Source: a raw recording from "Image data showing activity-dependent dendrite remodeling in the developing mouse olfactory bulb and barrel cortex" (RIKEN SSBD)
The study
The collection concerns dendrite remodeling in developing mice. In the first postnatal week, mitral cells prune their primary dendrites to a single glomerulus. Two-photon calcium recordings were made in living pups and acute slices, some without stimulus, others as odour trials in control pups or pups whose sensory neurons express tetanus toxin light chain (OSN-TeNT).

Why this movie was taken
It is one of several amyl acetate trials in a P6 control pup without the toxin, in vivo, with GCaMP6f in mitral/tufted cells (dendrites; glomerular layer inferred). Odour (1/1000 per archive, 1 in 100 per file name) lasted some tens of seconds; its timing and number are unknown, as is whether the pup was awake. Top: fluorescence, grey. Bottom: dF/F, black (0 or less) through purple and orange to pale yellow (0.6 or more), against a running 120 s median, blurred 4 µm. The strip is 509 x 16 µm (0.663 µm per pixel), too thin for whole glomeruli. 583 frames, 1.029 s apart, each the mean of 32 scans, cover 0 to 600 s. No motion or bleaching correction: movement and focus drift alter both panels; fine speckle is noise.

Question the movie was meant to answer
Does calcium signal change along this strip during the trial and, if so, where, when and how widely?

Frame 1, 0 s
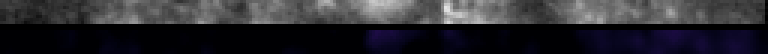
Mitral and tufted cells are the output neurons of the olfactory bulb. Their primary dendrites branch into tufts inside glomeruli, where sensory axons sharing one odorant receptor release glutamate and local interneurons shape the response. At P6 many mitral cells are still pruning towards a single glomerulus, and work in this field suggests that activity guides this choice. GCaMP6f brightens when calcium enters these dendrites through glutamate receptors and voltage-gated channels, so it reports depolarisation and firing only indirectly, and at one sample per second single spikes blur together. Amyl acetate should excite the glomeruli whose receptors bind it; because the sensory neurons carry no toxin here, that input can reach the dendrites. Spontaneous activity is also possible.

The dendrites now appear close to rest. Their fluorescence is uneven, with denser or better-labelled neuropil in several patches and an especially bright, sharply bounded structure near mid-strip, but resting brightness mixes expression, dendrite density and calcium. dF/F is near zero along most of the strip, with only faint elevation in one mid-strip patch and across much of one end. That could be mild ongoing activity, or slight drift or bleaching relative to the baseline; one frame cannot decide. No strong odour-like response is present.

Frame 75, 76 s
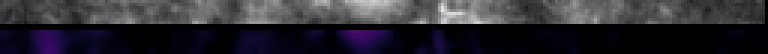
The dendrites in the mid-strip patch are having brief, separate calcium rises rather than one sustained odour response. Each lasts one or two samples: about 0.35 dF/F at 10 s, weaker at 22-29 s, 0.3 at 34 s, and past the 0.6 display limit at 49 s before vanishing by 51 s. The sharply bounded structure keeps its place through 49 s, so movement does not explain these. Such recurrence in one place fits dendrites of one glomerulus depolarising together, probably in spontaneous bursts, but without odour timing an evoked burst cannot be excluded.

Dendrites at a second site, near the end opposite the one elevated at 0 s, fire with them weakly at 26 and 76 s but mostly on their own: they reach nearly 0.5 dF/F over about 25 µm at 55 s and 0.35 at 72 s, with weaker signal at a place roughly halfway to mid-strip. A third patch, beyond the bounded structure, rises once at 37 s to about 0.28.

The tissue slides by about 5 µm as the end site brightens at 53-55 s and creeps back after 72 s, so that activity may accompany a movement of the pup. The narrow signal at the structure's edge through 56-75 s is displacement, and mid-strip darkness then cannot be read as silence.

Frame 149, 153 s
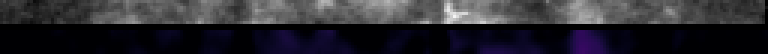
Dendrites in the mid-strip patch now fire in clusters of bursts, each burst lasting a second or two. They rise repeatedly to about 0.3-0.4 dF/F at 77-82 s, are quiet by 89 s, return at 110-121 s with nearly 0.5 at 118 s, and then burst every 2-3 s from 135 to 149 s, passing the 0.6 display limit at 137 s. The sharply bounded structure is close to its usual place at 137 s and raw fluorescence jumps only in the patch, so calcium is the clear cause. Repeated excitation of one tuft, probably by glutamate shared among its dendrites, would explain such trains; reviewed work in neonatal bulbs attributes spontaneous activity to that route (PMC11873734).

Dendrites at the end site have their own episode at 108-112 s, at about 0.35 dF/F with the halfway place weakly active, and join mid-strip at 138 s. The two are therefore sometimes coactive and sometimes separate.

At 152 s the patch beyond the bounded structure rises to about 0.2 while mid-strip is low, probably activity in another tuft. Movement limits the reading between episodes: tissue slides about 5 µm at 93-108 s and again near 130 s, dimming mid-strip below baseline, and the weak bands at 114 and 140 s accompany displacement in the other direction.

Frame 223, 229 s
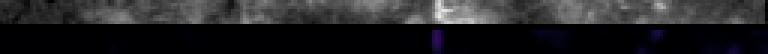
Dendrites at three sites now take turns, each depolarising as a local group for one to a few seconds. The mid-strip tuft bursts at 155 s and 162 s to 0.3-0.4 dF/F and at 191-193 s to about 0.5, over roughly 25-35 µm, with near-silence at 178 and 203 s. The sharply bounded structure and its branch are in focus at 191 s, making movement an unlikely cause. The signal is cut off by the strip's edge, so the active tuft probably extends beyond it.

Dendrites at the end site fire for about 4 s at 185-188 s, reaching 0.35, with the halfway place at about 0.25 and mid-strip only weakly raised. At 216 s the patch beyond the bounded structure brightens, and it peaks at about 0.35 at 221 s with raw fluorescence rising there too. This recurrence strengthens the calcium reading of 152 s and suggests separate glomeruli with their own drive. In awake neonatal mice from P3 onward, spontaneous activity is likewise a glomerulus-specific patchwork that persists with the nostril closed (PMC11873734).

From about 205 s the tissue rests some 4 µm from its usual place and mid-strip fluorescence sits below baseline, so its darkness at 216-229 s is not proof of silence; the narrow edge signal is displacement.

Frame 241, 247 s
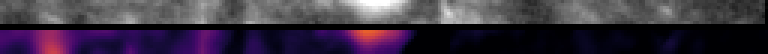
Dendrites at the end site and then in the mid-strip patch depolarise within about two seconds of each other, and the tissue moves at the same moment. Both are near baseline at 244 s. The end site reaches 0.4 dF/F at 245 s and about 0.55 at 246 s, mid-strip follows at 246-247 s with about 0.4 over roughly 30-40 µm, and a weaker rise appears at the halfway place. Beyond the sharply bounded structure, tissue stays near baseline.

That structure, held some 4 µm off its usual place since about 220 s, slides back by 247 s and loses its branch. Mid-strip had been dimmed while displaced, so part of its rise, and of the weak, widespread one, may come from a new focal plane. The mid-strip signal nevertheless matches earlier bursts with little displacement in size and shape, and raw fluorescence at the end site rises severalfold, which favours calcium at both. Joint activation at a movement could reflect arousal of the pup, a spontaneous burst or odour; one episode cannot tell.

Earlier, at 234-236 s, a spot about 10 µm wide beside the structure brightens briefly without a shift, probably calcium in one or a few processes rather than a whole tuft.

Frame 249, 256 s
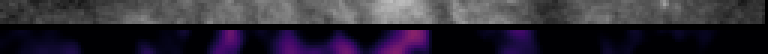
Dendrites in the mid-strip patch and at the end site follow different time courses, so their joint rise at 247 s was not one shared, lasting activation. Mid-strip GCaMP6f falls close to baseline by 248-249 s, recovers weakly at 251-252 s, then rises sharply at 255 s to nearly 0.5 dF/F before dropping by 256 s. The end site stays at 0.2-0.4 through 251 s, dips at 252-253 s, rebounds to about 0.25 at 254 s and is quiet at 255 s. Brief bursts mid-strip and a prolonged, stepwise-decaying episode at the other site would explain this. They may belong to different glomeruli with separate input, though odour timing remains unknown.

The tissue slides about 10 µm along the strip during these seconds, a large displacement for this recording and probably a strong movement of the pup. The weak bands between the sites move with it, and they and the ridge left mid-strip at 256 s are probably displacement. Raw fluorescence itself jumps mid-strip at 255 s while neighbouring tissue barely changes, which supports calcium there, although displacement may inflate its size.

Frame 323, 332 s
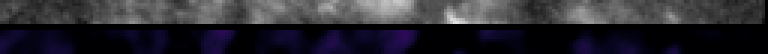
Dendrites in the mid-strip patch keep bursting strongly while the end site fires in separate episodes. With the tissue displaced by about 10-15 µm, mid-strip GCaMP6f rises to about 0.4 dF/F at 263 s and past the 0.6 display limit at 275-276 s over nearly 40 µm, then falls back within a second to the displaced ridge. The ridge keeps its shape and fades as the tissue returns after 280 s, so it is displacement; the abrupt jumps above it are calcium. Mid-strip bursts again at 308 s to 0.3, at 327-329 s past the limit for about 3 s, and at 331 s to 0.4, before falling to a trace at 332 s.

The end site is quiet at 281 s, holds about 0.3 dF/F from 292 to 297 s over roughly 25 µm, and is back at baseline by 306 s. The halfway place is active with it at 292 s, while mid-strip shows only weak signal. Raw fluorescence brightens at the end site, which is dim at 332 s in nearly the same tissue position, so displacement alone is a poor explanation. At 325-329 s it rises to about 0.2, just as mid-strip takes off.

Separate episodes with occasional overlap support separate glomeruli sharing an intermittent drive. The edge signal at 299-320 s is displacement.

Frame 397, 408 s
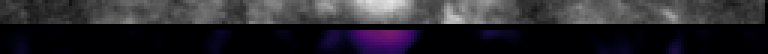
Dendrites in the mid-strip patch depolarise together in four strong bursts and several weaker ones. GCaMP6f rises to 0.3 dF/F at 338 s and past the 0.6 display limit at 341 s, is almost flat at 344 s, begins to rise at 358 s and passes the limit at 359 s and again at 363 s, and is back at baseline by 370 s. Another burst reaches nearly 0.5 at 387 s and a weaker one 0.2 at 407-408 s. Most last one or two samples, so the drive stops quickly and calcium is cleared within a second or so.

Movement explains this poorly. Raw fluorescence jumps mid-strip while neighbouring tissue barely changes, and the bursts occur at several tissue positions. The 387 s burst shows that the tuft still fires while the tissue is displaced by about 4 µm, when its resting signal is dimmed. The narrow signals at 372-398 s, beside the structure and at another tissue edge, are displacement.

The patch beyond the bounded structure lights up alone at 336 s, to about 0.25, and rises at 392 s to nearly 0.2 above a slight displacement signal. The end site is only faintly active, at 383-387 s. Repeated, brief activation of one patch supports a tuft sharing a common drive, perhaps spontaneous bursts; no response lasting tens of seconds is evident.

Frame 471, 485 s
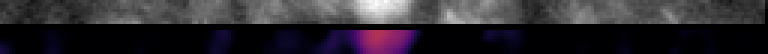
Dendrites at the end site and in the mid-strip patch alternate and sometimes fire together. The end site leads with a long episode, reaching nearly 0.4 dF/F at 411 s and staying above 0.2 for about 5 s, with the halfway place at about 0.2 while mid-strip is near baseline. Mid-strip then bursts at 415-416 s to 0.3 and at 421 and 423-424 s to 0.4-0.45. The two sites are active together at 438 s, mid-strip alone at 445 s at 0.3, and both again at 468 s and 472 s, with mid-strip at nearly 0.4. A drive that reaches both tufts, such as a change in the pup's arousal, is one possibility; it would add to their own separate bursts.

The tissue jerks by 2-3 µm at 409-424 s, so the off-centre 421 s peak may be partly movement, but raw fluorescence jumps of this size need calcium. At 428-434 and 453-463 s it is displaced by about 5 µm, and mid-strip darkness then cannot be read as silence.

At 459 s the patch beyond the bounded structure brightens to about 0.25, though it was faint at 434 s in similarly displaced tissue. Mid-strip returns to near baseline at 475-479 s before rising to about 0.3 at 485 s, so 472 and 485 s are separate bursts rather than one long response.

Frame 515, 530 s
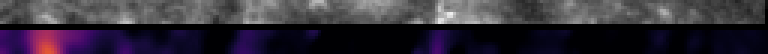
Dendrites in the mid-strip patch keep bursting, and other sites take turns between the bursts. The rise under way at 485 s passes the 0.6 display limit at 486 s and is gone by 487 s. Further bursts reach about 0.5 dF/F at 498 s and 516 s, with weaker ones at 495, 500 and 520-523 s, and near-silence at 492 and 507 s. Such short bursts mean that drive to the tuft ends quickly each time and calcium is cleared within about a second.

At 492 s the halfway place, about 20 µm wide, brightens alone to roughly 0.15 dF/F. It is quiet at 500-507 s in nearly the same tissue position, so calcium is likely, here without the end site with which it often rises. At 513-514 s the patch beyond the bounded structure rises to 0.15-0.2 over about 25 µm as the tissue slides, probably with some calcium; the structure's edge signal is displacement.

By 529-530 s the site near one end is depolarised, at about 0.35 dF/F over roughly 25 µm with weaker flanks. Raw fluorescence rises there too, and it was silent at 523 s with the tissue similarly placed.

Sites alternating within seconds fit intermittent, partly independent drive, although odour may trigger some bursts.

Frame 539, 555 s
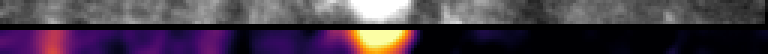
Dendrites at the end site and in the mid-strip patch fire in turn and then overlap. The end site peaks at nearly 0.5 dF/F at 534 s, with the halfway place at 0.2; mid-strip follows at 538 s with a single burst of about 0.4 and is back at baseline by 542 s. From 551 s the end site rises again to about 0.27, mid-strip starts at 553 s, and by 555 s mid-strip exceeds the 0.6 display limit while the end site reaches 0.35. The true mid-strip peak is unknown, as it was in the earlier bursts that passed the limit. The active area is about 40 µm wide with a rounded border, as expected for part of a glomerulus extending beyond the strip.

The tissue stays within about a micrometre from 534 to 546 s, so the 538 s rise is not displacement, and the end site's darkness after 536 s is probably a real pause, because it was bright in the same position. Between 549 and 555 s the tissue slides back by 5-6 µm, which restores some dimmed mid-strip signal but cannot produce so large a rise; the weaker rise between sites may be partly movement.

The end site has again begun a few seconds before mid-strip at a shift of the tissue. A shared drive tied to movement or arousal, coincident spontaneous bursts or odour could each explain that.

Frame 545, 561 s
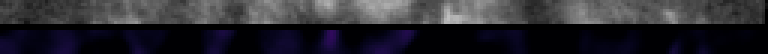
Dendrites in the mid-strip patch stay strongly depolarised for about 4 s, then shut off abruptly. GCaMP6f remains near or above the 0.6 display limit from 555 to 559 s, easing at 557 s and strengthening again by 559 s. It falls to about 0.2 at 560 s and is near baseline at 561 s. Because GCaMP6f usually decays within about a second, the plateau probably needs continued firing or closely spaced bursts, and the fall suggests that drive to the tuft stopped, allowing calcium to be cleared. Glutamate spillover and shared dendritic excitation sustain such depolarisations in other studies. The sharply bounded structure moves only slightly, so movement cannot explain this roughly 40 µm rise and fall.

The site near one end fades by 558 s while mid-strip remains active. Surrounding tissue dims too, so focus may contribute, but the site is still quiet when brightness partly recovers at 561 s. The differing durations support partly independent drive. This is longer than many earlier bursts, yet not a response lasting tens of seconds.

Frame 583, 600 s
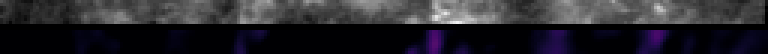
Dendrites in the mid-strip patch recover from their long burst within seconds and fire again, though now in brief bursts. After a quiet stretch from 561 to 577 s, GCaMP6f there reaches about 0.35 dF/F at 578-579 s and 0.25 at 583 s, then passes the 0.6 display limit in a single sample at 591 s, with near-baseline frames just before and after. The plateau therefore did not exhaust the tuft's excitability.

Other sites fire around these bursts. The end site rises at 574-576 s, to about 0.27 dF/F at 575 s, with the halfway place weakly active at 574 and 577 s; it leads mid-strip by about 3 s. At 583 s a spot about 13 µm wide just beyond the bounded structure brightens to about 0.3 with little tissue shift, probably calcium in one or a few processes. All sites are near baseline at 587 and 594 s.

At 600 s the tissue has slid about 4 µm, so the signals at the structure's edge and a bright spot beyond it are probably displacement.

Across the trial, activity is local, intermittent and mostly brief. Partly independent glomerular drive, probably spontaneous bursts, fits best, with some episodes shared between the end site and mid-strip.

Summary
Mitral and tufted cells receive sensory input through dendritic tufts in glomeruli, where glutamate, interneurons and coupling between dendrites shape shared depolarisation. GCaMP6f reports the resulting calcium entry. Here the dendrites were near rest at 0 s, then showed local, intermittent and mostly brief calcium rises throughout the trial. A mid-strip patch about 40 µm wide, probably part of one glomerular tuft, was the most active: it burst every few seconds within clusters and passed the 0.6 dF/F display limit at 49, 137, 276, 328, 341, 359, 363, 486, 555-559 and 591 s. A site near one end, about 25 µm wide, fired in longer episodes, strongest at 55, 109-112, 185-188, 245-251, 292-297, 411-416, 530-534 and 551-555 s, often with a weaker place halfway to mid-strip. A patch beyond the sharply bounded structure fired more rarely, as at 37, 152, 221, 336 and 459 s. Such turns suggest partly independent drive, probably spontaneous bursts, as in the glomerulus-specific patchwork reported in neonatal mice (PMC11873734). The narrow edge signals, recurring whenever the tissue slid by about 5 µm, and the mid-strip ridge at 256-290 s are displacement.

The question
Largely yes. Calcium signal changes along this strip, locally and many times, most convincingly mid-strip, where about 70 rises stand out and movement explains the large ones poorly. Most events cover about 20-40 µm and last one to a few seconds; no rise fills the strip and none lasts tens of seconds. Odour timing is unrecorded, but two other trials of this pup help. In Image0007 one glomerulus-sized site brightens strongly every 120 s, at about 31-39, 152-158, 272-278, 393-399 and 512-519 s, and in Image0006 a weaker site does so too, which is probably the odour cycle. The same test finds no such locking mid-strip here. The patch beyond the bounded structure rises close to those times at 37, 152, 392 and 513 s, but also outside them and most strongly at 221 s, so an odour response there is only a possibility. If this trial used that cycle, the strongest activity was not odour-driven. Displacement dims the mid-strip patch for long stretches, and at 250-290 s exceeds 10 µm, so weak or slow responses could be hidden.

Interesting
1. The end site tends to fire at or just before a tissue shift, and mid-strip often follows within 1-4 s (246, 327, 415, 555, 578 s). Arousal or movement of the pup may drive several glomeruli, on top of their own bursts; changes of focus could add to the link. My confidence is moderate for the timing and low for the cause. Recording body movement and respiration with a full-field, motion-corrected view would test it.

2. End-site rises fell 50-58 s into four of five 120 s cycles (55, 292-297, 411-416, 530-534 s), some 20 s after the odour response seen in the other trials. This could reflect the end of the stimulus, an after-effect or chance, because the site also fires at many other times. My confidence is low; recorded valve times and blank trials, compared with OSN-TeNT pups, would settle it.

3. Mid-strip dendrites held a plateau of about 4 s at 555-559 s and then shut off within about 2 s, whereas most bursts lasted one or two samples. Glutamate spillover and shared dendritic excitation may have sustained it; in rat bulb slices, long depolarisations coincide in cells of one glomerulus (PMC6709216). I am confident of the event but unsure of its mechanism. Glutamate imaging, or blocking glutamate receptors in slices, would test it. Bursts were not commoner late in the trial, so no change of state needs explaining.

